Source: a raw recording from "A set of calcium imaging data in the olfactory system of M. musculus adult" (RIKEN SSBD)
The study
The authors use in vivo two-photon GCaMP imaging in adult mice to compare activity during nasal airflow (natural breathing, artificial sniffing or continuous flow) and during odors at several dilutions, from sensory neurons to mitral/tufted cells.

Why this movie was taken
It is one trial of a series pairing benzaldehyde or valeraldehyde with periodic or continuous airflow. Here the file label suggests valeraldehyde 1:100 with continuous airflow instead of sniff pulses; the odor itself may be pulsed. The tissue is olfactory bulb, inferred to be mitral/tufted cell dendrites in glomeruli. GCaMP variant is not recorded. Both panels show the same 509 x 24 µm strip (0.66 µm per pixel, enlarged 3x). Top: gray fluorescence, lightly smoothed. Bottom: dF/F against the 47-52 s mean, 4 µm blur: black no change, red +30%, yellow +80%, white +150% or more, blue -25%, cyan -50%. There are 207 frames, 0.106 s apart, each the mean of 3 scans, covering 47.0-68.8 s of a 76 s recording. Odor times are not recorded; onset near 54 s is only inferred from sampled trials of the series. No motion or bleaching correction; detector offset not subtracted.

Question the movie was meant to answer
Does fluorescence in this strip change around the odor period under continuous airflow, and if so where, when and in which direction?

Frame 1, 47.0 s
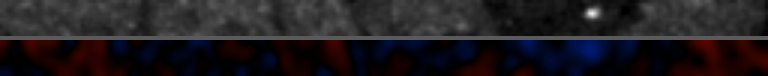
This strip crosses the glomerular layer of the olfactory bulb, where sensory axons expressing the same odorant receptor converge on the apical dendrites of mitral and tufted cells. Odor-driven glutamate release depolarizes those dendrites, calcium enters, and GCaMP brightens. Periglomerular and short-axon cells can hold the response down, so a glomerulus may be excited, suppressed or unaffected. Sensory neurons are also known from other work to respond to airflow pressure itself. Steady flow should remove the sniff-locked drive and leave a more constant mechanical input, against which the trial tests the added odor, probably valeraldehyde.

The tissue now appears to be in its baseline state, several seconds before the inferred odor onset. Finely mottled neuropil, probably dendritic tufts, fills most of the strip, and faint darker seams may mark glomerular borders. A dark gap roughly 100 µm wide interrupts it, perhaps a vessel or poorly labelled tissue, and holds one bright body about 10 µm across, possibly a strongly expressing juxtaglomerular cell. Calcium departs only weakly from the reference mean, with small rises and dips scattered along the neuropil and no whole domain recruited. The dip around the bright body is less trustworthy, because dim baseline exaggerates noise in dF/F.

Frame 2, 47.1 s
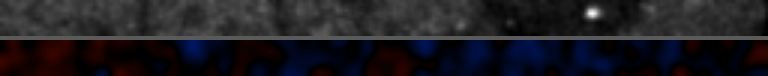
The glomerular neuropil stays at baseline, with no glomerulus recruited or suppressed. The weak calcium-signal patches have mostly rearranged within a tenth of a second: the slight elevation in the neuropil beyond the dark gap has largely gone, and shallow dips now sit in other places. GCaMP usually takes a few tenths of a second or longer to decay after dendritic calcium falls, so patches that vanish this quickly, without following glomerular borders, are probably mostly photon noise or slight tissue movement rather than synaptic events. Only the first stretch of neuropil, farthest from the gap, is mildly raised in both frames, which is too little to call activity.

The bright body keeps its position and brightness, so the tissue has not shifted appreciably. This flicker sets the floor: an odor response should cover a coherent glomerular domain and last over many frames.

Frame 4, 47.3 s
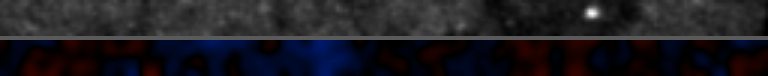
The glomeruli remain near baseline, with no excited domain. The first stretch of neuropil, which I had noted as mildly raised, drops slightly below the reference at 47.2 s and partly recovers a tenth of a second later. That swing argues against sustained dendritic calcium there and fits noise better.

One patch behaves differently: a dip in the neuropil between that stretch and the dark gap deepens over successive frames to about 7% below reference. It now spans roughly 40 µm, nearly from one dark seam to the next. Mouse glomeruli are typically 50-100 µm wide, so this could be most of one small tuft, where calcium is falling after spontaneous input or where local inhibition is briefly stronger. It is only about 0.2 s old, so noise or slight axial movement remains possible, although patches of similar size elsewhere scatter by only a few percent. It would count as suppression only if it persisted. The bright body holds steady, so there is no obvious lateral shift.

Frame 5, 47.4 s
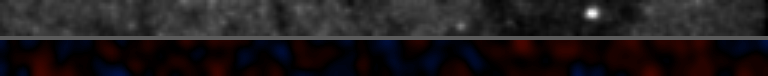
The glomeruli are still at rest, and the possible local suppression I raised at 47.3 s has not held. The dip between the first stretch of neuropil and the dark gap goes from about 7% below reference to about 1% above within one frame. Lasting inhibition by periglomerular or short-axon cells should hold a tuft's calcium down for longer. A quick burst of input could lift GCaMP this fast, and the dip did span nearly the whole patch between two seams, so a brief real fluctuation in one small tuft remains possible. With no overshoot and only a few frames, it cannot be separated from noise or a brief axial movement.

The neuropil beyond the gap now sits slightly above reference, as it did at 47.0 s before fading in a tenth of a second. The weak rise also extends into the poorly labelled gap, so it does not respect tissue borders as input to one glomerulus should. The bright body is unchanged.

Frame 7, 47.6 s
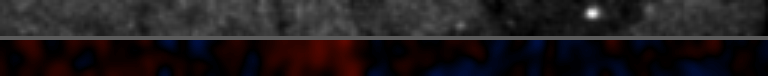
One part of the neuropil, between the first stretch and the dark gap, now shows the first rise that looks like a glomerulus. Calcium signal climbs by about 7% across roughly 50 µm, fills the strip's full depth, and ends sharply where brighter neuropil meets dimmer neuropil. The patch was near reference at 47.5 s, so the rise took about 0.1 s. It is the patch that dipped by a similar amount at 47.3 s, which hints that this one tuft fluctuates. That speed and extent would suit a brief burst of excitation shared by the tufts of sister mitral/tufted cells. With odor onset inferred near 54 s, it would probably be spontaneous or airflow-driven. Sensory axons need not be its source: in anesthetized rats, blocking the olfactory nerve left spontaneous bulb firing largely unchanged (PMC3166066).

It is still a single frame, and slight axial movement could brighten one region this way, even though the bright body stays put. Real dendritic calcium should leave GCaMP elevated here for several frames. Beyond the gap, the weak rise noted at 47.4 s persists at 47.5 s, then fades, consistent with noise.

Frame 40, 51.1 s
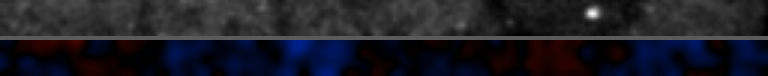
One small glomerulus, the patch that rose at 47.6 s, is spontaneously active before the odor. At 50.4 s its calcium jumps by about 11% in one frame, across its whole width of roughly 45-50 µm, with a sharp edge on both sides. Neuropil on either side stays within about 3% of reference, so tissue movement is an unlikely cause. The rise is down to about 3% at 50.5 s, and from 50.6 to 51.1 s the tuft sits about 4-7% below reference.

A brief burst shared by sister mitral/tufted tufts, followed by a lull or by inhibition from periglomerular cells, would explain the sequence. Intrinsic bursting, sensory input driven by the airflow, or centrifugal input could start it. The sharp borders favour a real event and strengthen the burst reading at 47.6 s, though both rises are small.

Other neuropil dips by only 1-5% around 51 s, while the gap beside the bright body rises by about 4%. These changes are close to noise, and the gap's dim baseline inflates its rise. No glomerulus shows a sustained response.

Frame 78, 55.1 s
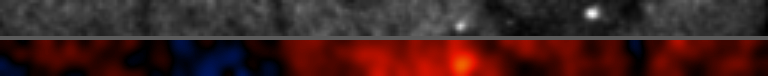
The bulb is now probably responding to odor, with different glomeruli active in turn. Glutamate from sensory axons probably depolarizes the tuft beside the dark gap first: its calcium signal is up about 80% across roughly 90 µm at 54.5 s, exceeds 150% at 54.6 s, and is near reference by 55.0 s. The narrower glomerulus on its far side, where the 51.1 s dip lay, peaks at 54.8-54.9 s and is still fading. Such staggering probably reflects different receptor affinities or local inhibition.

Flanking neuropil dips together from 54.6 to 54.9 s, then recovers, suggesting lateral inhibition by short-axon and periglomerular cells. The steady bright body argues against lateral movement.

The gap brightens late, with a sharp far edge, so I correct my vessel reading: it probably holds a dim glomerulus. This rapid decay also weakens my argument that earlier swings were too fast for GCaMP.

At 55.1 s the first tuft rises again, with a small bright spot at its edge. Rhythmic input, a new odor pulse or release from inhibition could explain that; one frame cannot decide.

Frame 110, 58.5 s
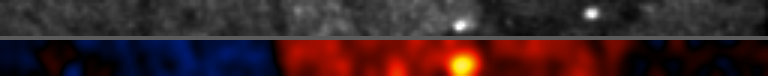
The two neighbouring glomeruli are still driven rhythmically, but one is losing its response. The larger tuft peaks every 0.60 s, near 100% at 55.3 s and still about 82% at 58.2 s. The narrower glomerulus peaks about 0.2 s later in every cycle, and its peaks shrink from nearly 60% to about 20%. From 57.6 s its troughs fall slightly below reference just as its neighbour fires. Adaptation of its sensory input could shrink the peaks; growing inhibition by periglomerular or short-axon cells would also explain calcium falling below rest.

The cycle varies by only a few hundredths of a second. That regularity favours odor arriving in timed pulses despite the continuous-airflow label, although breathing or bulb circuits could pace it.

The small body at the larger tuft's edge, probably a juxtaglomerular soma, follows each cycle to the top of the scale. Its troughs climb from about 57% at 55.7 s to about 92% at 58.1 s, while the tuft returns to within about 10% of rest, so calcium probably accumulates because it clears slowly.

Flanking neuropil dips 0.1-0.2 s after each of the larger tuft's peaks and rises slightly between them. The dips fit lateral inhibition. The tissue hardly shifts sideways, but axial movement is not excluded.

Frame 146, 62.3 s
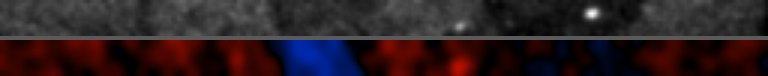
The rhythmic drive has ended, and the bulb now shows its rebound. The larger tuft peaks for the last time near 60.0 s, is back at reference by 60.4 s and skips every later cycle, so odor input has probably stopped.

The narrower glomerulus had almost lost its response, with peaks of only 10-15% from 59 s and troughs about 10% below reference. When the rhythm stops it drops to about 20-25% below its pre-odor level at 60.6-61.4 s, across its full width of roughly 48 µm, then recovers to about 15% below by 62.3 s. Because it dipped below rest while odor cycles continued, suppression was probably building then and was unmasked when excitation ended. Inhibition by periglomerular cells or hyperpolarization could cause it. Either way, this tuft must have had tonic calcium beforehand.

Flanking neuropil does the reverse: it rises about 10-15% above reference at 60.5-60.7 s, and its two stretches before the narrower glomerulus fade to about 5-8% by 62.3 s. This suggests release from lateral inhibition. Opposite changes across a sharp border argue against bleaching or movement.

The small body declines from about 65% to 22% over two seconds, far more slowly than its tuft, consistent with slow calcium clearance.

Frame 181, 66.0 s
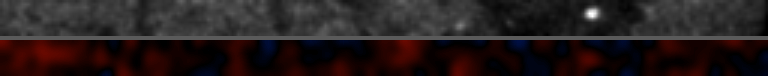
The narrower glomerulus has largely come out of its post-odor suppression, and the strip is near its resting state. Its tuft was about 15% below reference at 62.3 s. By 65.4 s the deficit is only about 4%; it is still about 5% at 65.6-65.7 s and gone at 66.0 s. Recovery over about five seconds after the rhythm ended argues against bleaching and suggests that inhibition or hyperpolarization of the tuft is wearing off, letting tonic calcium return. The remaining swings resemble those before the odor.

The larger tuft stays within about 5% of reference for more than one former 0.60 s cycle, supporting the end of odor drive. The small body at its edge has dropped from 22% to about 7-9%, completing most of its slow calcium clearance. The flanking neuropil's rebound has also shrunk to a few percent.

The bright body in the gap is still raised by about 8%, although the gap around it is back near reference. It rose together with the gap when the odor response began, so this is a lingering rise rather than a late one. A cell that clears calcium slowly would explain it, though a slight axial shift is not excluded.

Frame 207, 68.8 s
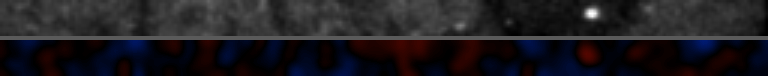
The glomeruli have settled back to rest, and the odor response does not return. The larger tuft beside the gap stays within about 5% of reference for a full former cycle, and the small body at its edge no longer stands out, so its calcium has probably cleared.

The narrower glomerulus is weakly raised at 68.4 s and slightly low at 68.7-68.8 s, each time by about 4% or less. It no longer holds a steady deficit, so suppression has worn off and these swings match its pre-odor ones.

The first stretch of neuropil wanders between about 3% below and 4% above reference from 68.0 to 68.8 s. The rebound I noted at 62.3 s has therefore faded completely, as a temporary release from inhibition should. Neuropil beyond the gap tends to move with it, which could reflect shared input or slight axial movement, though the swings barely exceed noise.

The bright body in the gap stays mildly elevated, as it has since the odor period. This could be a lingering calcium rise in one cell, or a slight focus change.

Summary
In each olfactory bulb glomerulus, sensory axons excite mitral/tufted tufts while local interneurons restrain them; GCaMP reports the resulting calcium. From 47.0 s to about 54.4 s the strip rested, except that one narrow glomerulus fluctuated by up to about 11%, most clearly at 50.4 s. The larger tuft beside the dark gap then fired ten times, 0.60 s apart, exceeding 150% at 54.6 s and peaking last near 60.0 s. Its later peaks declined only slowly, from about 98% to 74%. The narrower neighbour peaked about 0.2 s later in every cycle and lost most of its response, falling from about 60% to 10-15%, with troughs below rest from 57.6 s. A dim glomerulus in the gap rose by about 15-20%, and flanking neuropil dipped after each peak, probably through lateral inhibition. When the rhythm stopped, the narrower glomerulus fell 20-25% below reference and flanking neuropil rebounded by 10-15%; both largely recovered by 66.0 s. The small body, probably a soma, cleared over several seconds. By 68.8 s the strip was nearly at rest.

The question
The movie answers most of this. Fluorescence changes from about 54.5 to 60.3 s: two neighbouring glomeruli brighten rhythmically, the gap brightens more steadily, and flanking neuropil dips. After 60.4 s the narrower glomerulus is suppressed while the flanks rebound. Under continuous airflow the larger tuft shows no 0.6 s rhythm before odor; in a benzaldehyde trial with periodic airflow it oscillates at 0.60 s before odor, so it can follow airflow pulses. The same regular 0.60 s cycle appears in a repeat trial and in benzaldehyde trials labelled continuous airflow, which favours pulsed odor over breathing. Sideways movement stays below about 1 µm; axial movement is uncorrected. Without stimulus and breathing records, the movie cannot confirm odor timing, odor identity or what sets the rhythm.

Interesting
1. The narrower glomerulus changes from excitation to suppression, beginning while odor cycles continue. Growing inhibition, hyperpolarization or sensory adaptation could contribute; other work reports odor suppression of ongoing activity in about a third of mitral/tufted cells (PMC6597857). The decline and suppression recur in a repeat trial, so I am confident of them, not of the cause. Block GABA receptors locally and image the sensory axons too.

2. The neighbours keep a lag of about 0.2 s through all ten cycles. Receptor affinity or lateral inhibition could encode odor by timing. I am confident of the lag, which spans only two frames, so its exact size needs faster imaging. Test several concentrations, and silence short-axon cells.

3. Flanking neuropil dips with each cycle and rebounds at the end. In a benzaldehyde trial the first stretches still dip while neuropil beyond the gap is excited, so whole-field movement is unlikely. Lateral inhibition is the likely cause, but untested here. Silence short-axon cells with movement corrected.

4. The small body's troughs climb to about 90% by 58.1 s, and it clears slowly. It may integrate repeated input, or simply buffer calcium more than dendrites do. I am unsure of cell type. Label it, and compare single with repeated pulses.

